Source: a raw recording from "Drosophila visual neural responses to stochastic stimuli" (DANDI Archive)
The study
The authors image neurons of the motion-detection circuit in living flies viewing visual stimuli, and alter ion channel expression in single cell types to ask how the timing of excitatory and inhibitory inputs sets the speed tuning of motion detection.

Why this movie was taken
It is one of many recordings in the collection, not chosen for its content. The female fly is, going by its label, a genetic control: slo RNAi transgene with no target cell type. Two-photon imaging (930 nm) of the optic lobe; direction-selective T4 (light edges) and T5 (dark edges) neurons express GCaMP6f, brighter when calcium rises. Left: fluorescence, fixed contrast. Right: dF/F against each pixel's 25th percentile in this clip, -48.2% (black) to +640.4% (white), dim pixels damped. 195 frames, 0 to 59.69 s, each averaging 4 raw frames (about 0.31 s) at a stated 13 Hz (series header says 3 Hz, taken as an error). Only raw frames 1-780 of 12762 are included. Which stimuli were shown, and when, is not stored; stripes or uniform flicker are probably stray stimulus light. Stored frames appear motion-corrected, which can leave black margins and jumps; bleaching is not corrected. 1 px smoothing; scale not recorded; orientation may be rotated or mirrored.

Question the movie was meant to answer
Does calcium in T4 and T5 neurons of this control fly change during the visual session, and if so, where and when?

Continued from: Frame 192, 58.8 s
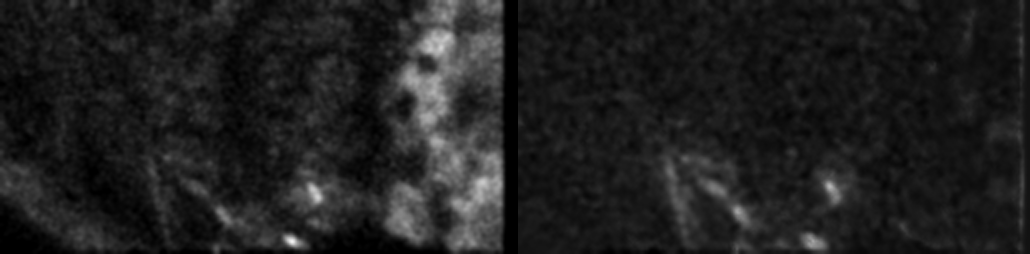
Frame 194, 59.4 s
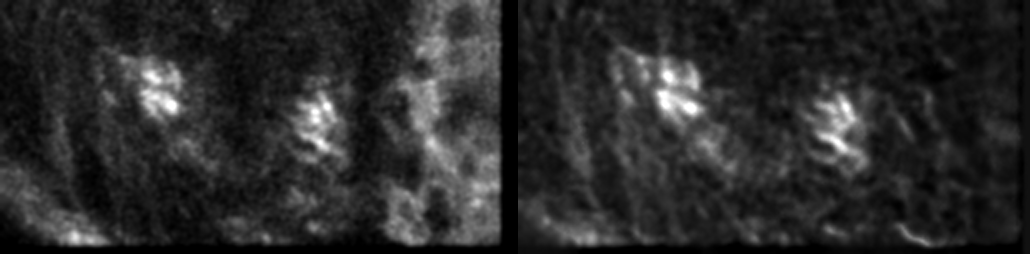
T4 and T5 activity travels inward from the field edge, so the fifth response is also a moving sequence, as a passing edge recruiting retinotopic neighbours would produce. It runs in the direction of the first two responses and opposite to the third and fourth. By 59.1 s GCaMP6f fills a ring and short chain at one site and a curved cluster at the other. By 59.4 s both peaks have advanced the same way. A bead that was weak ahead of the ring becomes one of the brightest points, while the ring dims to a haze in place, which suits calcium rising in the next cells and clearing from the last. The two sites stay clearly separate and lie again in the outermost bands, favouring the same paired layers as in the first response.

Fibres light up progressively farther from the cell bodies and the corner band brightens from the same end as in the first event, perhaps connecting neurites or dendrites joining in.

The cell bodies show relief-like edges and the field margin shifts, but against the activity's direction, so movement does not carry the advance; refocusing may still sharpen structures and speed the ring's loss. The response is still strong here, so its decline is not seen.

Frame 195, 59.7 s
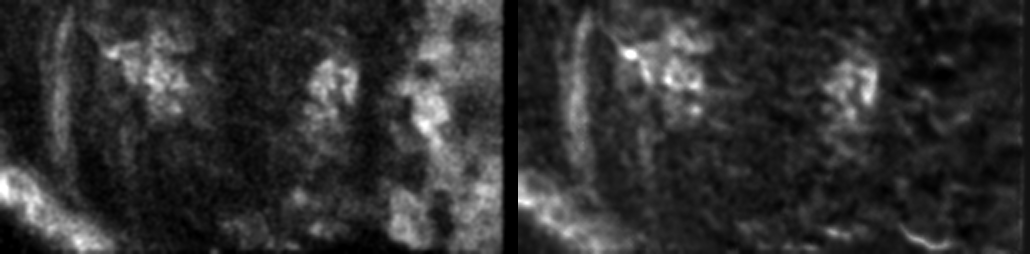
T4 and T5 activity keeps advancing in the same direction, so the fifth response is still under way as the clip ends. The smaller site's curved cluster gives way to a ring further along, with a faint haze behind. At the larger site, the brightest beads break up into weaker rings, while two beads that were dim at 59.4 s brighten almost in place where an oblique fibre enters the neuropil. Their stable positions favour calcium rising in newly recruited neurites, as a moving edge would produce.

The corner band's peak spreads to its far end and a long strand beyond the larger site brightens strongly, the same order as in the first response. The soma on the inner border of the mass lights up at the same stage as it did then, which argues for calcium, although the tissue is displaced.

Overall, this control fly's neuropil responds five times, about 11 to 13 s apart, with rest between: twice in one direction, twice in the opposite one, then in the first again. Another control fly of this dataset (rec_15983050) responds at nearly the same times and with the same order of reversals, so moving visual stimuli are very probably the cause. Stimulus identity and exact layers remain unknown.

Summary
T4 and T5 neurons compare light- or dark-edge signals from neighbouring visual points. Known work shows that differently delayed excitation and inhibition make them direction-selective. Calcium entering active cells brightens GCaMP6f in their neurites. This control, whose slo channel should be intact, rested near reference until 10.5 s. Its neuropil then responded five times, starting at about 10.8, 22.8, 34.2, 46.2 and 58.8 s. Each time, beads, rings and fibres lit up and activity passed through the neuropil, usually at two sites, as a moving edge recruiting retinotopic neighbours would produce. The first two responses moved one way, the third and fourth the opposite way, and the fifth again like the first, which it closely repeats. The first four each lasted roughly one to two seconds; the clip ends during the fifth. Several cell bodies also brightened: one at the inner border and one at the outer edge with the first and third responses, two just before the third reached the view, and another outer one strongly from 40 to 43 s. The tissue shifted during the responses, but only after each had begun.

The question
Largely answered. Calcium in T4/T5 neurons rises five times, in local neuropil sites that travel, at 10.8–12.3, 22.8–24.0, 34.2–36.0, 46.2–48.3 and 58.8–59.7 s. Every onset comes while the cell-body mass is still in place, and shifts near 16–18, 28, 39 and 52.6 s bring no response. In the first, second and fifth events the tissue moves against the activity. Some cell bodies stay raised for seconds. Another control fly in the dataset (rec_15983050) responds at nearly the same times with the same reversals, so visual stimulation is very probably the trigger. Refocusing still prevents trusting amplitudes or decay times. Speed tuning and the stimulus itself cannot be read from this movie, and the seconds depend on the 13 Hz rate.

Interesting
1. Layers follow direction. The resting neuropil has four bands. The first, second and fifth responses use mainly the outermost two, the third and fourth mainly the inner two. Lobula plate layers 1–4 receive front-to-back, back-to-front, upward and downward signals (PMC5997761), so layers 1 with 4 and 2 with 3 would suit opposite diagonal motions. The segregation is clear; the layer names are a guess. Test: identify layers and log stimuli.

2. The corner band lights as a wave in the first, third and fifth responses, reversing with direction, but stays near rest in the second and rises only briefly in the fourth. It may hold T4 dendrites (medulla layer 10), with light edges in the odd responses and dark edges in the even ones. The pattern is seen; the explanation is a guess. Test: image T4 or T5 alone with single edges.

3. Tissue shifts follow the onsets. Flies move their retinas to track visual motion (PMC10103069), which might tug the optic lobe, but similar shifts also occur at rest. The order is clear, the cause unknown. Test: film the eye and add a calcium-insensitive marker.

